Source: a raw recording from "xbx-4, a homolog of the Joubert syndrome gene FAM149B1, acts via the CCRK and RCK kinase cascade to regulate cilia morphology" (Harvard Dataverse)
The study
The authors study XBX-4, the worm homolog of the Joubert syndrome protein FAM149B1, in sensory cilia. They film GFP-tagged XBX-4 in wild type and in dyf-18 mutants (DYF-18 is the worm CCRK kinase) in AWA, amphid and phasmid neurons.

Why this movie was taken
It is one of many recordings collected to make kymographs and measure particle velocities. All recordings were deposited, including ones filed as not moving or discarded; which group this one belongs to is not stated. It shows the head of a live dyf-18 mutant (allele not given for this file), imaged at the cilia of the AWA olfactory neuron. Grey is XBX-4::GFP, expressed from a gpa-4-derived promoter (inferred from the file name); dendrites and tissue autofluorescence may also appear. Single plane, one channel (488 nm), 512 x 512 px, 0.133 µm per pixel, 221 frames 0.301 s apart, 0 to 66.2 s. No stimulus is recorded; age, immobilisation and orientation are unknown. Light smoothing, fixed contrast with gamma 0.66 (bright spots may clip), no bleach correction. The stack was probably motion-aligned, so shifting black edges and whole-image jumps may be artefacts.

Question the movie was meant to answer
In a dyf-18 mutant, where is XBX-4::GFP in the AWA cilia, and does any of it move along them; if so, in which direction and how fast?

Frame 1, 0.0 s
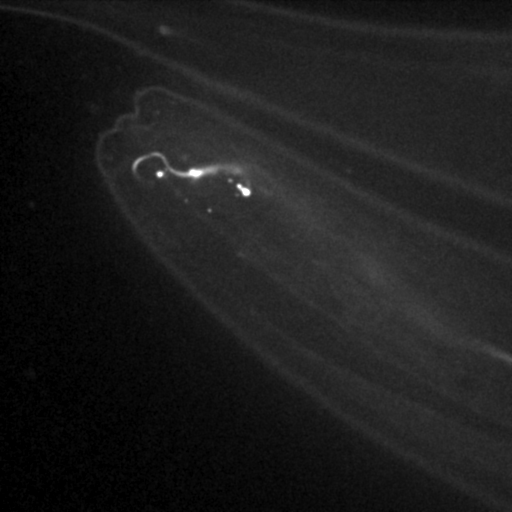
The AWA neurons are a bilateral pair of olfactory cells, each sending a dendrite to the nose that ends in a cilium. In wild type this cilium branches into fine filaments embedded in the amphid sheath glia. Intraflagellar transport (IFT) builds it: kinesin-2 motors carry trains outward and dynein-2 returns them, typically at around 1 µm/s. In other studies, CCRK-family kinases and the related MAK kinase DYF-5 restrain cilium length and shape axonemal microtubules, and loss of either elongates cilia (PMC9391949). This recording tests whether XBX-4 still enters the cilium, and moves there, when DYF-18 is missing.

At the start, XBX-4::GFP is concentrated near the nose tip and very uneven. It marks one thin, curling process, with at most a short faint spur leaving it beside a bright side punctum, continuous with an intense swelling and a broader, dimmer stretch behind it. The swelling is probably the ciliary base, the broader part the distal dendrite and the thin process the cilium. Alternatively, the bright posterior cluster is the base, since a faint link seems to curve toward it, and the swelling is an accumulation within the cilium. That cluster could also belong to the other AWA. Protein therefore probably enters the cilium without DYF-18, but one frame cannot separate moving trains from stationary or diffusing protein.

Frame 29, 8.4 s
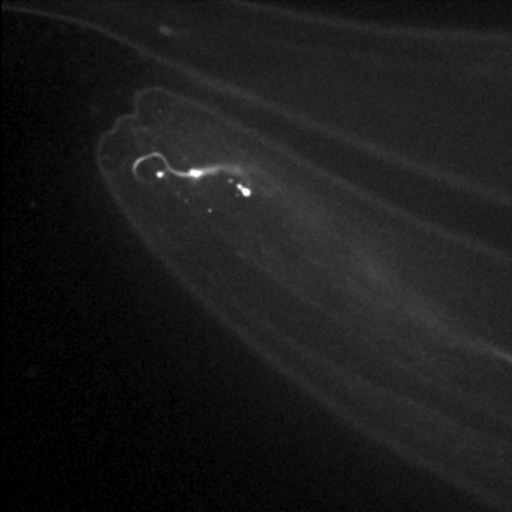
XBX-4::GFP moves outward along the thin process in this dyf-18 mutant. Over the first 7-8 s one brighter packet, about 15-25% above the local label while it is clearest, travels from roughly 3.3 µm beyond the swelling to about 7 µm, just past the crest of the curl. Its speed is close to 0.5 µm/s and it fades into the steady label there. Outward holds whether the swelling or the posterior cluster is the ciliary base, so this is probably anterograde IFT. The rate is slower than the typical 1 µm/s and near that reported for kinesin-II alone in worm cilia (about 0.5 µm/s, PMC7018031), but one packet cannot identify the motor.

Most of the protein does not share this motion. The swelling, the posterior cluster, the side punctum beside the curl and the curl's visible end all stay where they were, so those puncta are probably retained accumulations, though whether inside a cilium, at its base or in membrane nearby remains unclear. No comparable packet returns toward the swelling. Fainter trains could be lost against the continuous labelling, and exchange within the swelling could be masked by clipping.

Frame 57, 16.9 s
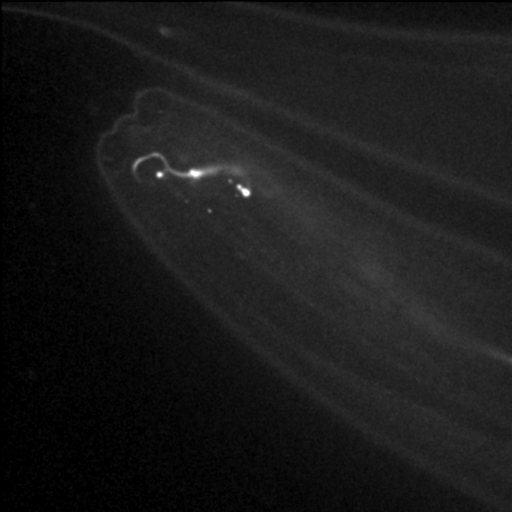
The dyf-18 mutant still holds XBX-4::GFP in the same uneven pattern, now for about 17 s, and no second packet follows the first. The swelling, the thin curled process, the side punctum and the posterior cluster keep their places, and no bright packet can be followed outward or back in this interval. The process and the swelling dim only slightly, together with tissue autofluorescence, which fits slow bleaching.

The persistence itself is informative. Freely diffusing cytosolic protein would typically spread across a swelling about 2 µm long within a few seconds, yet this one stays sharply brighter than the process and dendrite on either side. XBX-4 there is therefore probably bound, membrane-associated or continually re-concentrated, although a locally wider compartment would also look brighter. The compact puncta more likely reflect stable retention. Visible trains are thus sparse rather than continuous, but IFT carrying much less label than the first packet could still pass unseen.

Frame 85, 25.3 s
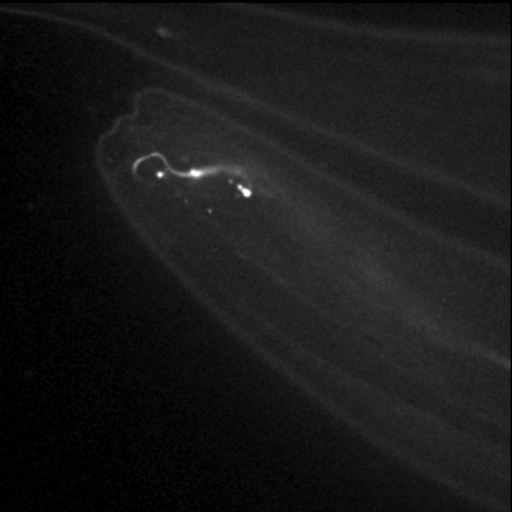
The dyf-18 mutant keeps XBX-4::GFP in the same places for a third interval, so the uneven pattern has now lasted about 25 s. The swelling, the side punctum and the posterior cluster neither merge, split nor travel, and the thin process keeps its curl without a followable packet. Its far end looks slightly fainter, but its visible extent does not change, so bleaching or a small tilt out of focus would explain that better than tip shortening or loss of protein.

Farther back, a faint strand, probably the AWA dendrite or its bundle, shifts sideways by about half a micrometre and is dimmer than before. It carries no discernible moving packet and stays much dimmer than the process, consistent with XBX-4 being concentrated at the ciliary end of the neuron, although much of this strand is out of focus. The shift probably reflects slight head movement or stack alignment rather than transport. Weak IFT inside the process is still unresolved.

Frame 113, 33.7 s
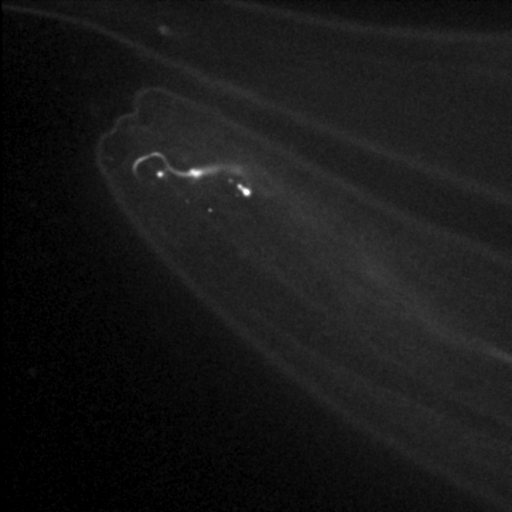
The dyf-18 mutant still retains XBX-4::GFP in the same compartments, now for about 34 s, with no net redistribution. The thin process, far end included, goes on dimming gradually while its end stays in the same place, which fits bleaching with some defocus rather than progressive shortening. The process is roughly 11 µm long, so a train at 0.5-1 µm/s would need about 10-20 s to cross it and should leave a continuous track. None is discernible here, which argues against bright, long-running trains in this interval but not against faint or brief ones.

The dendrite-like strand farther back shifts slightly sideways while the ciliary structures hold their spacing. This probably reflects a small bend or roll of the head, though alignment to the bright cilia could contribute. The side punctum and posterior cluster therefore seem physically anchored in the nose tissue, but that does not show whether they lie within the AWA cilium.

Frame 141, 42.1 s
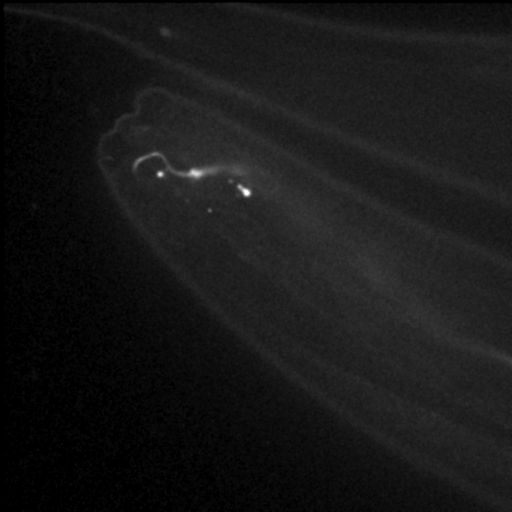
The dyf-18 mutant still holds XBX-4::GFP in the same compartments, now for about 42 s, with no net transfer between the swelling, the thin process and the puncta. The process is dimmer than at 33.7 s, at roughly 60% of its starting signal, while its path and visible extent stay the same. Bleaching, perhaps with a small focus drift, explains this more simply than export: the fading does not spread from one end, no bright packet is seen leaving toward the swelling, and tissue autofluorescence fades too. The side punctum and swelling have dropped by a similar fraction. The posterior cluster has apparently dropped less, but it clips, so this does not show that it holds XBX-4 more tightly.

The small satellite spots beside the posterior cluster also stay put. They could be vesicles, shed membrane or parts of a cilium crossing the focal plane. The stable curl fits a non-motile sensory cilium held by surrounding tissue. Weak or brief IFT remains possible.

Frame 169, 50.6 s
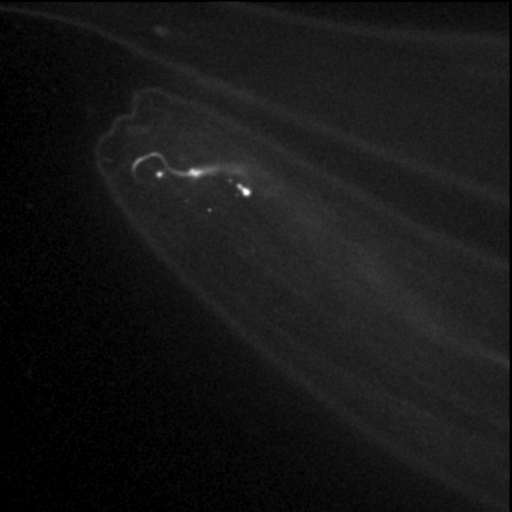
The dyf-18 mutant still keeps XBX-4::GFP in the same compartments, now for about 51 s, and no bright packet can be followed along the thin process in either direction. The process as a whole dims no further and its far end is slightly brighter than at 42.1 s, while the swelling and puncta stay level or fade slightly. A small tilt bringing the curl closer to focus, on top of slow bleaching, explains this better than gain or loss of protein.

The curl rounds out very slightly, and the nose cuticle shifts forward by about a quarter of a micrometre relative to the swelling and posterior cluster. Meanwhile, the dendrite-like strand farther back shifts and becomes less distinct. A slight bend or roll of the head probably moves the tissue and passively reshapes the cilium, so displacement this small should not be read as ciliary growth or transport. The puncta again show no independent travel, consistent with stable retention. Faint or brief IFT within the process remains unresolved.

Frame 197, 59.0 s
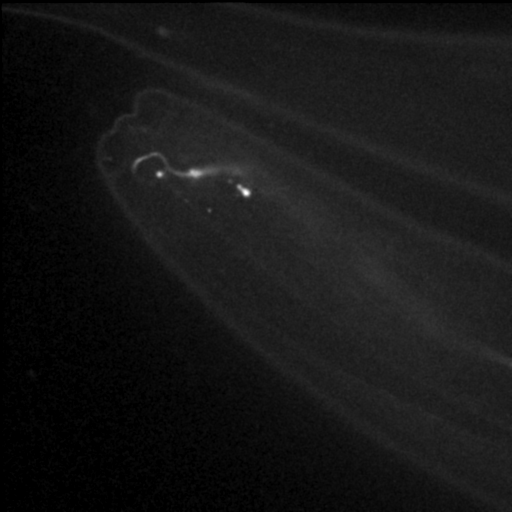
The dyf-18 mutant still holds XBX-4::GFP in the same compartments, now for about 59 s, but a second outward packet may be passing along the process. Between about 54 and 59 s a faint brightening, around 10% above the local label, advances from roughly 3.3 to 5 µm beyond the swelling, at about 0.4 µm/s. It is much weaker than the packet of the first seconds and only modestly above the fluctuations, so it is tentative. No inward packet stands out. The curled process, swelling and puncta are mostly dimmer, a shared loss that fits bleaching or focus drift better than export from one compartment into another.

The curl flattens slightly at its crest, and the nose cuticle moves back by about half the small distance it had advanced. This partial reversal supports passive bending of the head rather than ciliary growth.

A very faint trace of label, present since the start, runs from near the side punctum through weak spots toward the isolated spot. These puncta may therefore be bright stretches of another, mostly out-of-focus process, perhaps a side branch or the other AWA cilium, rather than free vesicles. Which of these it is remains a guess.

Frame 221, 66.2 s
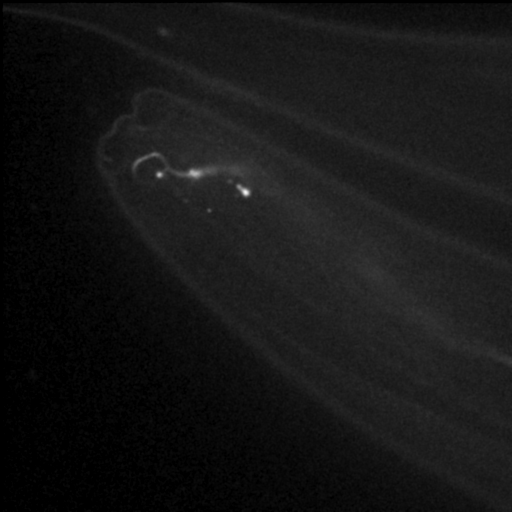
The dyf-18 mutant ends the 66 s recording with XBX-4::GFP in the same compartments as at the start. The swelling, side punctum and posterior cluster stay in place, and no clear packet can be followed along the thin process in these last seconds. The crest of the curl looks a little more angular, but the process keeps its extent, so slight bending or tilt explains this better than growth.

The faint trace between the side punctum and the isolated spot is hard to see in any one moment but persists when moments are combined. That keeps alive the idea of a second, thin process or side branch, mostly out of focus.

Overall, XBX-4 probably still reaches the AWA cilium without DYF-18, and at least some of it moves outward there: one clear packet near 0.5 µm/s early on, and perhaps a weaker one near 0.4 µm/s after 54 s. No return packet could be followed, and most visible protein is retained or in steady exchange. One clear event cannot give a typical speed or frequency, and neither the slow rate nor the scarcity can be attributed to loss of DYF-18 from this recording alone.

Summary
AWA is an olfactory neuron whose dendrite ends in a cilium at the nose. The cilium is built and maintained by intraflagellar transport (IFT): kinesin-2 carries trains outward and dynein-2 returns them. In other studies, CCRK-family kinases such as DYF-18 restrain cilium length and shape its microtubules (PMC9391949).

In this dyf-18 mutant, XBX-4::GFP is already uneven at 0.0 s. It labels a thin, curled process, probably the cilium, more weakly than a swelling that is probably the ciliary base. A broader stretch behind it is probably distal dendrite. A side punctum and a bright posterior cluster are also labelled. Over the first 7-8 s one packet moves outward along the process at about 0.5 µm/s. The overall pattern persists through 66.2 s, so most of the protein is probably retained or in balanced exchange. Around 50.6 s the nose and curl shift slightly, then the nose partly returns by 59.0 s, which fits passive head bending. By the end the process has about half its starting signal, and the swelling, puncta, distant dendrite-like strand and tissue autofluorescence are dimmer too. Bleaching explains most of this. The process fades least around its crest, which suggests some tilt or focus change as well.

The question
The movie answers this partly. XBX-4::GFP is probably inside the AWA cilium without DYF-18: the thin process is labelled throughout, with the strongest accumulations in the swelling and posterior cluster. Calling these cilium and base rests on shape alone, with no ciliary marker.

Some of it moves. One clear packet travels from roughly 3.3 to 7 µm beyond the swelling at about 0.5 µm/s, probably anterograde. A weaker outward one, at about 0.4 µm/s between 54 and 59 s, is tentative. No return movement could be followed, and the puncta do not travel. In a quiet stretch, a packet 15-20% above the local label would have been detectable, so fainter trains may be missed. One clear packet is too few for a typical speed or frequency. The rate is near that reported for kinesin-II alone in worm cilia (PMC7018031), but the motor is not identified. Another dyf-18 recording from the same set shows many one-way tracks, so the scarcity here is not a general feature of the mutant, and blaming DYF-18 loss needs matched wild-type measurements.

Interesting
1. The side punctum may be the tip of the curled cilium, or lie on a side branch. A faint arc with a weak spot continues the hook toward it, but a short spur also leaves the process beside it, and a faint trace runs on toward the isolated spot. Protein may collect where trains turn around. Low confidence: these could simply overlap, or the punctum could be a vesicle. A z-stack with membrane and IFT markers would test this.

2. The process is curled and shows at most one faint spur, whereas wild-type AWA cilia branch finely, and two wild-type recordings of this set show forked endings. Without DYF-18, the axoneme may fail to branch or may overgrow its space and bend. The curl is clear, but the cause is uncertain because branches could be out of plane or unlabelled. Membrane and tubulin markers in mutant, rescued and wild-type worms would test this.

3. The swelling and posterior cluster, about 7 µm apart, both remain the brightest sites. One may be the ciliary base and the other retained membrane or the opposite AWA's base. Retention is moderately certain, identity is not. A transition-zone marker would identify them, and photobleaching each would separate anchoring from exchange.

